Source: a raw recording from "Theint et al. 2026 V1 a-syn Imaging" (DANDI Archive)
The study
Lewy body dementias involve alpha-synuclein aggregates in cortical neurons and impaired visual perception. Thy1-jRGECO1a mice were injected in primary visual cortex (V1) with alpha-synuclein pre-formed fibrils, which seed aggregates, or a control solution, then imaged awake through a cranial window over the following months. The authors ask how this pathology affects spontaneous and visually evoked activity.

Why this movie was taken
It is one of many recordings, not chosen for what it shows, and may be uneventful. An awake, head-fixed mouse faces a black screen 8 months after injection; the file does not say which injection. The plane is in upper layers of V1, depth not given. jRGECO1a, a red calcium indicator, brightens in neurons and their processes when they fire; it does not report aggregates. Left: fluorescence. Right: rise above baseline (dF/F, each pixel's 30th percentile in this clip), black 0% to white +62%; faint flickering grain is photon noise. The clip covers 59.6 s in 150 frames, each averaging 4 raw frames taken at 10 Hz, so brief events are blurred. Pixels are 1.1 µm. Frames were aligned sideways; motion in depth remains; bleaching is uncorrected. The view may be rotated or mirrored.

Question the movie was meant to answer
What spontaneous calcium activity, if any, occurs in this field without visual stimulation, where, and how often?

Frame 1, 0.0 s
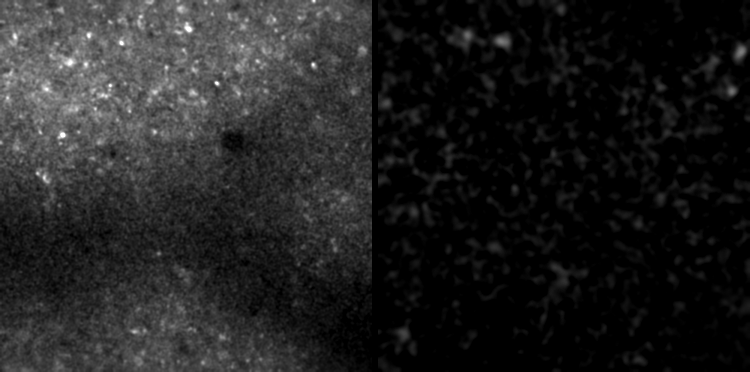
The field is a thin slice of upper-layer V1 in an awake mouse, where the dendrites and axons of Thy1-expressing excitatory neurons are woven into dense neuropil. When a neuron spikes, calcium enters through voltage-gated channels and binds jRGECO1a, which brightens quickly and then fades as calcium is pumped out; in Thy1-jRGECO1a visual cortex the signal halves in about 110–180 ms [PMC6181368]. With a black screen, such events would reflect recurrent cortical drive, long-range input and behavioural state rather than visual patterns. The recording asks how much of this activity remains 8 months after injection; neither the injection nor any aggregate can be read from this signal.

Among the neuropil glow lie faint rings about 10 µm across, probably cell bodies whose nuclei exclude the indicator, and many smaller bright puncta. The puncta may be neurites cut in cross-section, or lysosomes, where jRGECO1a accumulates and stops responding [PMC4846379]. The broad dark band is probably the shadow of an overlying blood vessel, and the small round gap may be a vessel running through the plane, so silence there is weak evidence of inactivity.

At this moment the network looks mostly quiet: dF/F stays near baseline apart from a few modest, compact rises in the brighter neuropil and at one edge. These could be small calcium events already under way, but one frame cannot separate them from noise.

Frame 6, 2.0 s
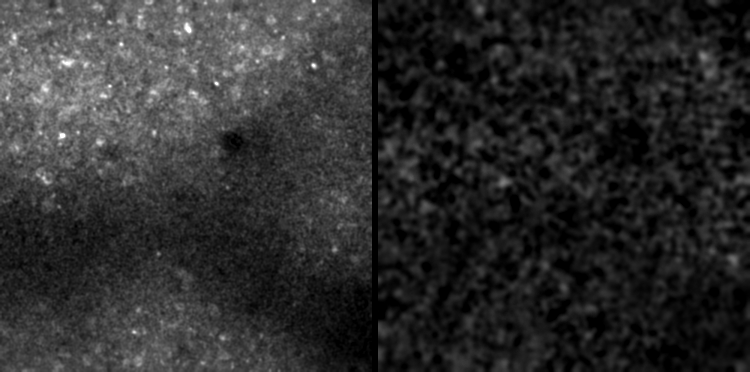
Spontaneous firing here is sparse and brief: a few neurons light up almost together against a quiet network. At about 1.2 s one compact body in the brighter neuropil and two in the patch beyond the dark band rise sharply above baseline. One frame later the first is much weaker and the other two are largely gone. A fast rise and subsecond fall fit calcium influx from one or a few spikes followed by clearance. Shared input or a change in arousal could explain the near-coincidence, but so could chance, with only three sites.

The stronger distant site is a ring about 12 µm across, probably a soma with indicator excluded from its nucleus. The initial compact rises have faded, which suits decaying transients.

By 2.0 s the whole field lifts by about 7%. This is most likely a brief rise of calcium in the neuropil, the mass of fine axons and dendrites: the fine pattern of cell bodies and puncta keeps its place and contrast, which argues against a depth shift or a change in illumination. Neuropil fluctuations in mouse V1 are known to be coherent over at least 200 µm [PMC5519560].

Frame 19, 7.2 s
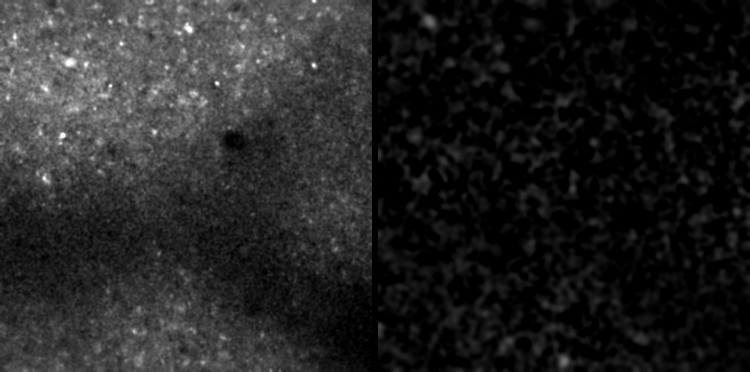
The network stays sparse, and different small sets of cells take turns rising. A body near one edge flashes at 2.4 s. At 4.8 s compact sites brighten in the near neuropil, at the field's edge and in the patch beyond the dark band, while the neuropil lifts diffusely across the field; most have faded by 5.6 s. One of these sites looks larger as it rises and shrinks again, as expected when a soma lights up around a bright spot that was already there.

The main event comes at 6.0 s, when two bodies in the brighter neuropil, about 200 µm apart, rise strongly in the same frame. The one nearer the field's edge holds its level through 6.4 s and is still faintly raised at 7.2 s, whereas its partner has dropped to less than half by 6.4 s. With an indicator this fast, the longer signal probably means that the first neuron kept spiking. Shared input could start them together, though one coincidence may be chance. Both rise in place while the surrounding puncta stay still, so firing explains them better than depth motion.

The faint lift at 2.0 s has gone by 3.6 s, so it was not sustained neuropil activity.

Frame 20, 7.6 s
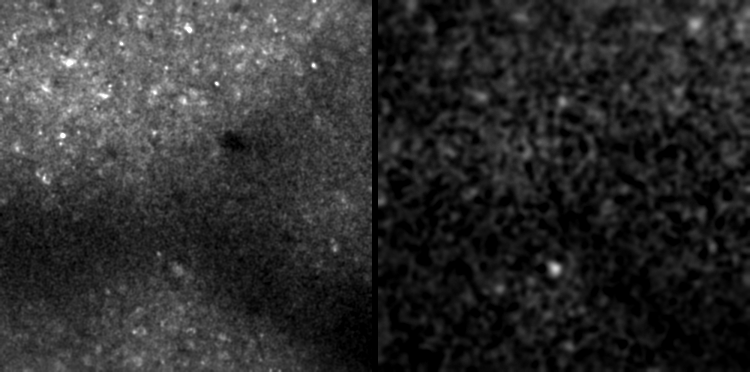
A neuron at the near margin of the patch beyond the dark band now gives a strong, compact rise, while dF/F lifts across much of the field, most clearly in the brighter neuropil. The rising structure was barely distinguishable at 7.2 s and now stands out in the fluorescence as a rounded body about 11 µm wide, so it is probably a small soma. Calcium entry during one or a few spikes would explain its onset within one averaged frame.

The broad lift is most likely diffuse neuropil activity, perhaps with an arousal change. The pattern of cell bodies and puncta elsewhere in the field is unchanged, so neither a general shift in depth nor a change in illumination accounts well for it, and the new body is more likely to have fired than to have drifted into the plane. Its decay would support that. The strong site of 6.4 s, near the field's edge, has faded further, consistent with continued calcium clearance.

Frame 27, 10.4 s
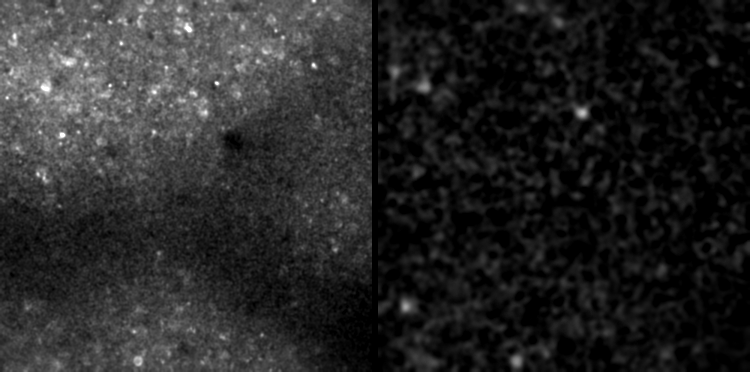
The network enters a busier spell, with cell bodies in the brighter neuropil rising in quick succession rather than as one synchronous burst. Two sites already faintly raised at 7.6 s brighten at 8.0 s. One stays high through 8.4 s and is quiet at 8.8 s. The other peaks at 8.4 s, fades unevenly over the next second and is gone by 10.0 s; since the indicator itself fades in a fraction of a second, that course suggests continued spiking. Sites near the field's edges join at 8.4 s, and two others rise at 8.8 s as the earlier ones fade. Recurrent or arousal-linked drive could recruit them in turn.

Another soma flashes at 10.0 s and has faded at 10.4 s, when different ones are raised. In the patch beyond the dark band, a ring, probably a soma around an indicator-poor nucleus, stays raised in both frames.

The body that rose at 7.6 s weakens by 8.0 s and is gone by 8.4 s. The tissue around it holds its pattern throughout, so this fall is better explained by calcium clearance than by its leaving the plane.

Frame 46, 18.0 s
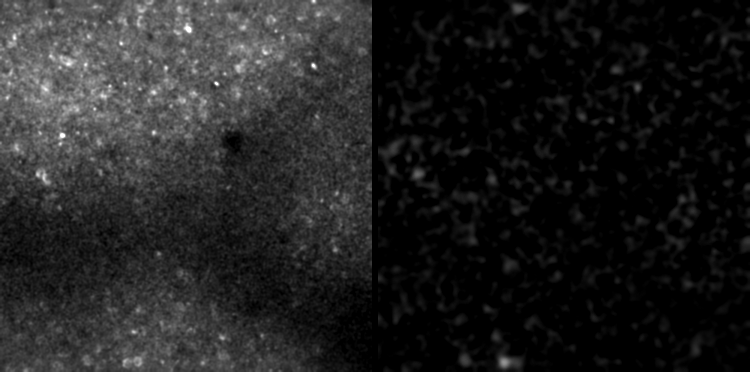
Firing stays distributed and brief, and at least one neuron is active again and again. A body in the brighter neuropil, still raised at 11.6 s, is near baseline at 12.8 s, flashes at 14.8 s with one of the strongest rises of the interval, is weaker at 15.2 and 16.0 s, rises again at 16.8 s and is nearly quiet by 18.0 s. Separate spike bouts explain this well, because it brightens each time at the same place among unmoving puncta.

Other cells take single turns: a body toward the far flank of the brighter neuropil at 11.2 s, another in the bright neuropil at 12.0 s, a rounded body near the field's edge at 12.8 s and a body in the far patch at 14.0 s. At 14.4 s neighbouring structures at the near margin of the patch beyond the dark band rise while the neuropil lifts across the field by about 7%; they lie roughly 30–40 µm from the neuron of 7.6 s, so different cells are involved. One persists to 14.8 s, and both are gone by 15.6 s. Shared input or arousal could recruit them with the neuropil.

By 18.0 s most of the network is quiet. In the far patch, a small body beside the ring seen at 10.4 s is now raised while the ring is not, suggesting that neighbouring neurons fire independently.

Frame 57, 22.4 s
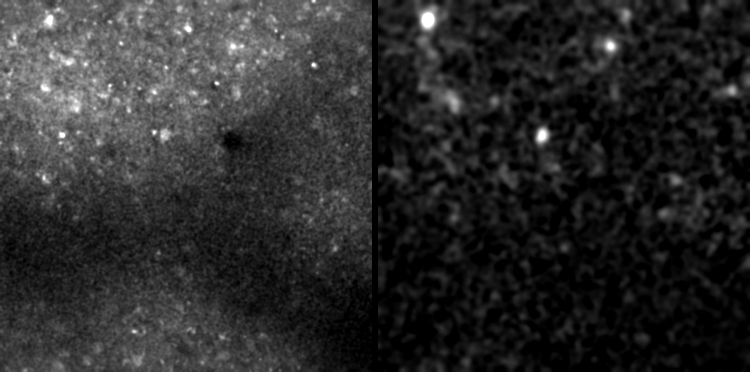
The network moves from quiet into two clusters of firing, mainly in the brighter neuropil. At 19.6 s one compact body there and one in the far patch, the latter already up at 19.2 s, are strongly raised. The first is dimmer but still raised at 20.0 s and near baseline by 20.8 s, the fast rise and fall expected as spike-driven calcium is cleared; the far-patch body has gone by 20.0 s.

The site near the field's edge that fired at 6.0 s rises at 20.0 s, is quiet at 20.8 s, returns at 21.6 s and is strongest at 22.4 s, so it probably fires in separate bouts, the later one adding more calcium. A ring-shaped soma elsewhere in the bright neuropil flashes strongly at 22.0 s and has all but gone one frame later. By 22.4 s a rounded body about 12 µm wide has risen beside a bright punctum that barely changes, again pointing to a firing soma.

The edge site's partner from 6.0 s, about 200 µm away, also climbs from 22.0 to 22.4 s. That this pair is active together twice hints at shared input, although chance is still possible after two episodes. The tissue pattern stays steady through the cluster, so depth motion does not account for it.

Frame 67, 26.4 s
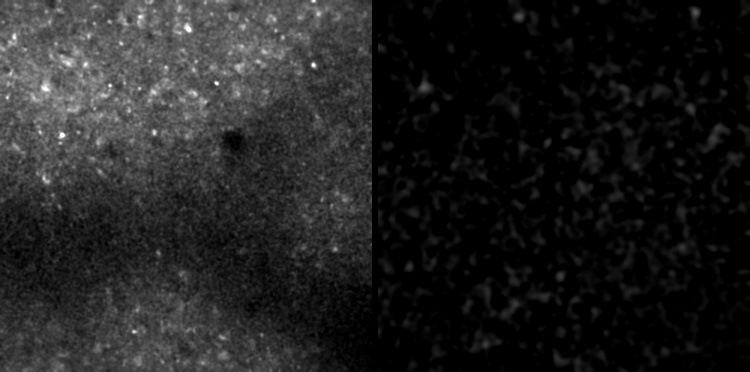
The firing cluster of 22.4 s winds down at different speeds in different cells, and the network returns to near silence. The rounded body beside the stable punctum is almost back to baseline by 23.2 s, as expected after a few spikes. The edge site that was strongest at 22.4 s fades unevenly and is quiet by 24.4 s. Its partner across the bright neuropil drops at 22.8 s, rebounds at 23.2 s and then fades to a faint remnant; a rebound cannot come from slow clearance, so it probably spiked again.

New cells join late: at 23.2 s a ring near that rebounding site, probably a soma, and a body in the far patch both rise, then weaken by 23.6 s. Another soma in the bright neuropil flashes at 24.0 s and a further one at 24.8 s. This staggered recruitment fits loosely shared drive better than one synchronous burst.

Two modest rises at 25.2 s do not persist. By 26.4 s dF/F is low nearly everywhere, including the neuropil. The pattern of somata and puncta matches the rest of the recording closely at that moment, so a fall in diffuse input explains the dimming better than a change of depth.

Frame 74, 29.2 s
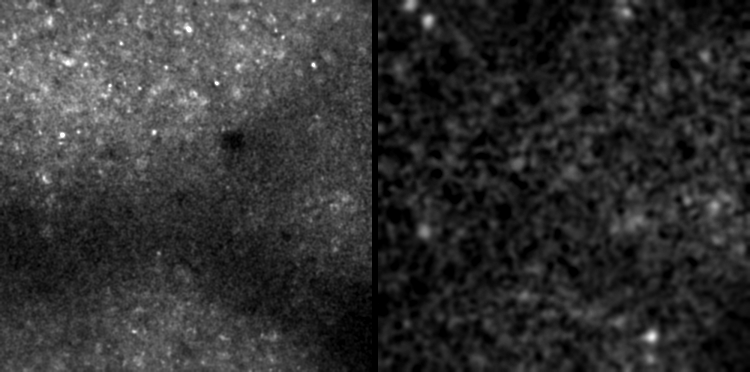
The network moves from near silence into a more active state, first through isolated brief events and then through a widespread rise. A punctum in the smaller neuropil patch flanking the dark band flashes at 26.8 s and is gone by 27.2 s. A site in the brighter neuropil rises modestly at 27.2 s, and a neighbouring soma fires more strongly at 27.6 s; both are quiet by 28.0 s. These fit a few spikes with rapid calcium clearance. Two neighbouring sites at the field's edge, one of them the cell that was strongest at 22.4 s, stay raised from 28.4 to 29.2 s, so repeated spiking probably sustains their calcium.

Meanwhile dF/F climbs across the field from 28.0 s and reaches about 10% at 29.2 s, when the flanking patch brightens diffusely and a small body in the far patch rises strongly. Arousal-linked or long-range input to many neurites could do this. The lift extends into the shadowed band, as it should, because the dimmed tissue beneath a vessel still contains neurites. The fine pattern of the tissue keeps its shape and contrast, so depth motion, or a blood-volume change altering light absorption, is less likely.

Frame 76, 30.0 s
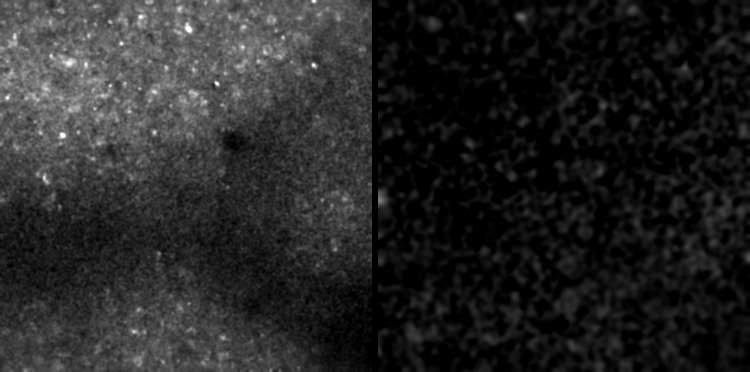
The active state was brief: the broad lift shrinks by 29.6 s, and by 30.0 s the network is nearly silent. The far-patch body is near baseline within one frame, and the diffuse signal in the smaller flanking patch falls by more than half. Calcium clearance after a short bout of input could account for both. The two neighbouring edge sites are both still raised at 29.6 s and at or near baseline at 30.0 s; with so fast an indicator, their second-long plateau probably needed continued spiking.

As the lift wanes, a new compact site near the flank of the brighter neuropil rises at 29.6 s beside a stable bright punctum and is gone at 30.0 s, a plausible single brief spike event.

The shadowed band dims together with the open neuropil while puncta and cell bodies keep their pattern, which fits a shared neuropil signal ending. So rapid a fall also makes a blood-volume explanation unlikely, because such changes usually take seconds.

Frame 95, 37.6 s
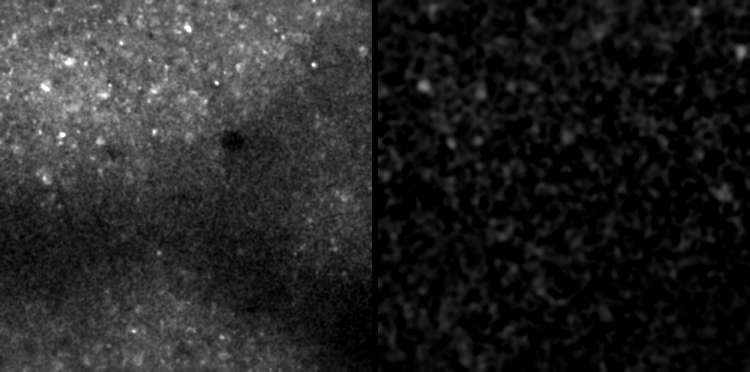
The network leaves near silence through scattered, separate firing, and several cells in the brighter neuropil prove to be repeat participants. It is nearly silent at 31.2 s; one soma there, also active at 24.8 s, flashes at 31.6 s. The body that fired repeatedly between 1.2 and 19.6 s brightens modestly at 33.6 s, is near baseline at 35.2 s, and brightens again at 36.0 and 37.6 s. Separate spike bouts with calcium cleared between them explain this well. A second soma, prominent in the busy spell of 8.0–8.8 s, stays moderately raised from 34.4 to 35.6 s, which probably needs continued spiking.

The strongest event is at 36.0 s, when a ring about 11 µm across lights up around a dark centre for a single frame, the clearest picture yet of a soma firing a brief burst. Other structures fire at 33.6 and 35.2 s, including an adjacent pair near the field's edge and a body in the far patch.

The neuropil lifts around 34.0 s and falls almost everywhere, shadow included, at 36.4 s. Somata and puncta keep their positions and contrast, so these swings most likely reflect shared input rising and briefly falling away.

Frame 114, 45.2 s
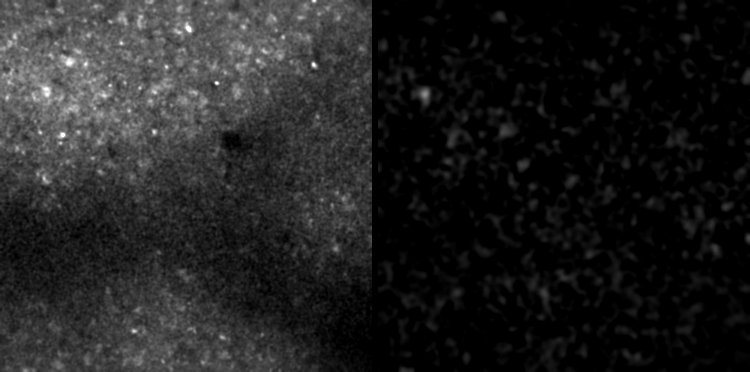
Separate neurons in the brighter neuropil keep firing in brief bouts. The cell raised at 37.6 s is near baseline at 38.8 s, up again at 40.0 s and stronger at 40.8–41.2 s, which fits spike bouts separated by calcium clearance. The neuropil swings around it: dF/F falls almost everywhere at 38.8 s, to about 7% below baseline, and stands about 7% above at 40.0 s, probably as shared input is withdrawn and returns, since the tissue pattern does not change.

The strongest event comes at 40.8–41.2 s, when a soma-sized body at the neuropil's margin by the dark band rises steeply, with a second body near it joining at 41.2 s. Both are gone by 42.0 s. A body in the far patch and another cell at the margin rise at 42.4 s. That margin cell fires again at 44.0 s together with one at the field's edge; both stand out against a quiet background, so they probably report real calcium entry, and are cleared by 45.2 s.

The rise at 45.2 s lies slightly beside the 37.6 s site, so it may belong to a neighbouring neuron or to the edge of the same cell; a further bout is not established.

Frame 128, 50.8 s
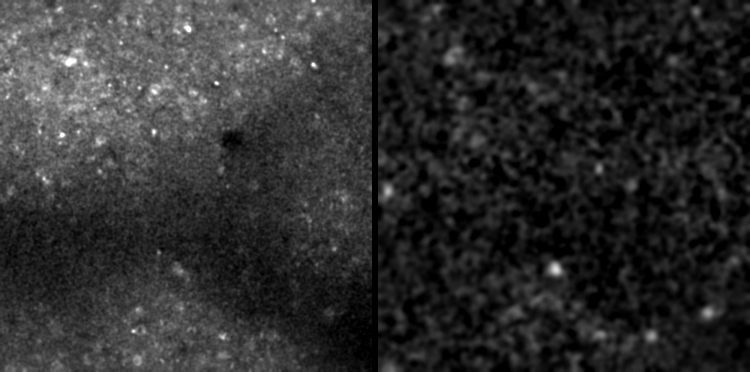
The network stays sparse until about 50.8 s, then several structures rise together, mostly in and around the patch beyond the dark band. Before that, different cells take turns. At 46.0 s the two bodies in the brighter neuropil that were active together at 6.0 and 22.4 s rise together again, about 200 µm apart. Recurrence of the same pair makes shared input likelier than chance. An adjacent pair in the far patch follows at 47.2 s and others there at 47.6 and 48.0 s, each soon back near baseline. By 48.8 s there is near silence, and from 49.2 to 50.0 s a site at the field's edge stays raised almost alone, probably through continued spiking.

At 50.8 s the strongest rise comes from the rounded body at the far patch's near margin that fired at 7.6 s, while the neuropil lifts by about 7%. The same soma is therefore recruited more than once during a broad lift, as shared or arousal-linked drive would do; the structures that rose nearby at 14.4 s were different ones. A couple of bright puncta dim here, so a slight change of depth may contribute. A faint body within the shadowed tissue also rises, a hint that dimly visible neurons there can be active.

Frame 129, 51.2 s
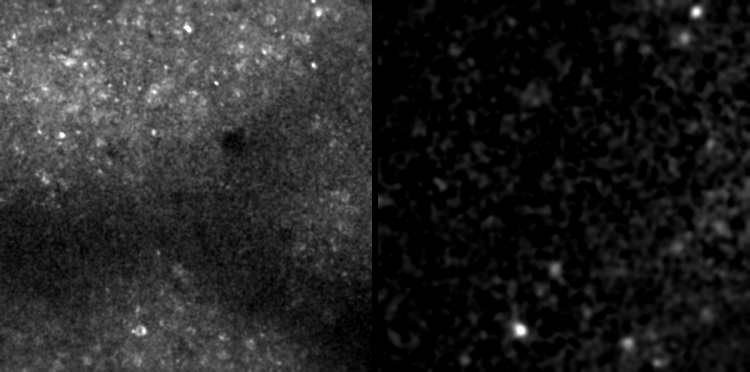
The network hands over from one set of active cells to another within a single averaged frame. The rounded body at the far patch's near margin drops to a weak remnant, the body in the shadowed tissue is also much fainter, and the earlier-active far-edge sites are near baseline, all compatible with calcium clearance after a few spikes. Meanwhile a ring about 12 µm across deeper in the far patch, the same soma that fired at 1.2 s, gives the strongest rise beside a bright punctum, and two neighbouring sites in the brighter neuropil near the opposite edge rise together.

Diffuse activity does not change uniformly: it falls across the brighter neuropil and the shadowed band but stays raised in the smaller flanking patch. Locally different input could do this. A couple of bright puncta are dimmer than before, so a slight shift in depth is possible, but most of the tissue keeps its pattern, so such a shift probably does not explain the whole fall. A decay of the ring while it remains visible would favour firing.

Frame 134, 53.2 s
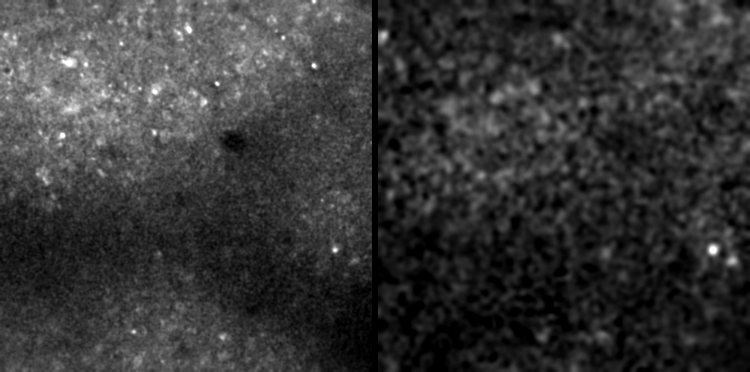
The ring-shaped soma in the far patch probably fires repeatedly, and then the brain itself moves. Its dF/F stays high from 51.2 to 52.0 s, longer than most events here, as if further spikes added calcium. At 52.4 s it is fainter but still recognisable although puncta throughout the tissue are smeared in one direction, and by 52.8 s it is no longer distinct. Calcium clearance would do this, but the movement overlaps it, so the decay cannot be timed. The paired edge sites are safer: both strengthen at 51.6 s, and over 52.0 s one fades away while the other weakens, ahead of the smear, suggesting staggered spiking.

So brief and tissue-wide a smear probably means that the mouse made a sudden movement. Afterwards the neuropil lifts gradually, reaching about 12% in the brighter neuropil and 15% in the flanking patch at 53.2 s, more than in the shadowed band. Synaptic input linked to movement or arousal fits this, though a slightly new depth could contribute.

In the flanking patch a punctum and a weaker neighbour rise at 52.8 s and persist at 53.2 s. Spiking could sustain them, but they appear just after the shift.

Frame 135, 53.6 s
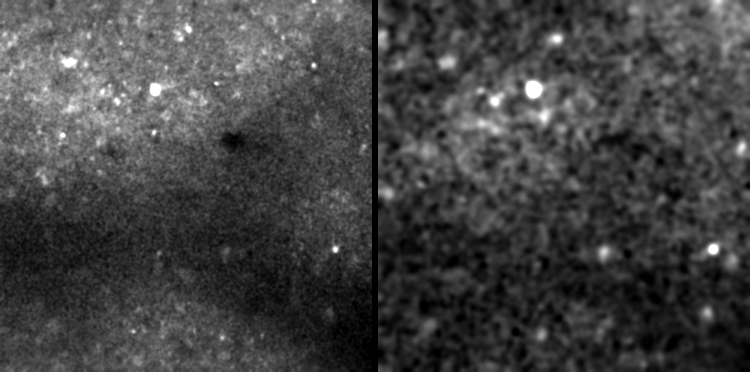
Activity across the field reaches its highest level so far: the neuropil lifts by about 20% where it is bright and by 9–13% in the far patch and the shadowed band, and many cells rise within the same averaged frame. The strongest is a body about 13 µm wide in the brighter neuropil, at the place of the soma that flashed at 10.0 and 24.0 s, now at the top of the dF/F scale, as several spikes would produce. Smaller sites around it rise too, as do structures at the field's edges, in the far patch and in the shadowed tissue, where one body was already faintly raised at 53.2 s. Coming about a second after the movement at 52.4 s, such joint recruitment of neuropil and somata fits arousal- or movement-linked drive, which this recording cannot measure directly.

The fine pattern of the tissue matches its usual appearance less well than before, partly because so many cells have changed and partly, perhaps, because the plane has not fully returned. The exact number of cells recruited is therefore uncertain. In the smaller flanking patch, the bright punctum stays raised while its neighbour weakens, so the two do not simply rise and fall as one.

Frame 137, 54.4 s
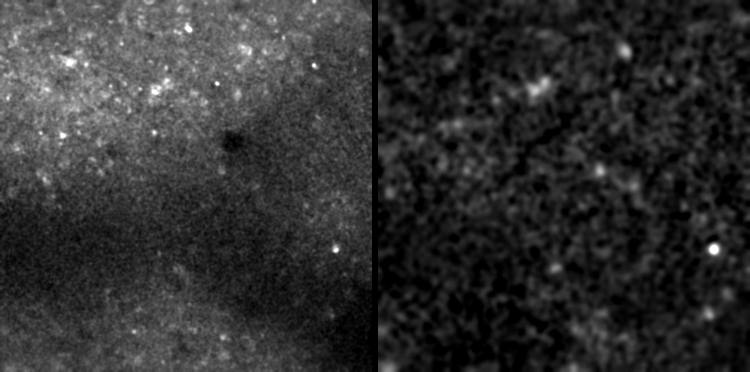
The widespread recruitment of 53.6 s breaks up unevenly. The neuropil is still raised at 54.0 s and falls to less than half of its peak by 54.4 s, as shared input wanes and calcium is cleared. The shadowed body and several smaller sites fade by 54.0 s, as expected after a few spikes. The strong soma in the brighter neuropil stays near the top of the scale at 54.0 s, while two sites closer to the field's edge strengthen, so these cells probably take up calcium on staggered schedules.

By 54.4 s the strong soma has dimmed, leaving a cluster of small puncta much like its appearance at rest. The simplest reading is that its cytoplasmic calcium has fallen and the spots within and around it remain, though incomplete return of the plane after the recent movement may also alter its form.

The punctum in the smaller flanking patch remains strongly raised, now for at least 1.6 s. It also flashed briefly at 26.8 s, when the tissue was still. Repeated spiking could sustain it, but a stable lysosomal spot carried into the plane at 52.8 s would also persist without decaying.

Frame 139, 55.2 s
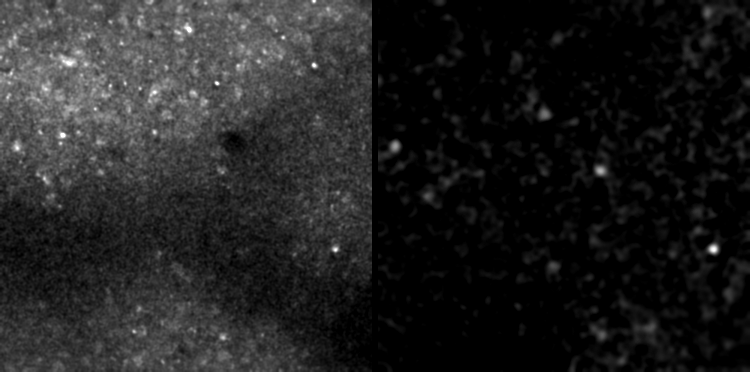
The network falls almost silent, but one body below the round gap, about 10 µm wide, probably fires through the decline. Already modestly raised at 54.4 s, it peaks at 54.8 s and is a little weaker at 55.2 s. A few spikes adding calcium, then clearance, fit this course, and the gap near it changes little. A site near the field's edge rises at 54.8 s and strengthens by 55.2 s as others fade, so firing is still staggered rather than shared.

The strong soma of 53.6 s is nearly back to baseline by 54.8 s. The faint rise at 55.2 s lies about 30 µm from it, at a site that also brightened at 53.6 s, so it probably belongs to another cell.

By 55.2 s the neuropil signal has dropped a little below baseline in the brighter neuropil, the far patch and the shadowed band, and hardly at all around the smaller flanking patch. Input ending at slightly different times in different patches would explain that, and the tissue has nearly regained its usual pattern. The flanking punctum has weakened but is still high after 2.4 s, so sustained spiking and a lysosomal spot both remain possible.

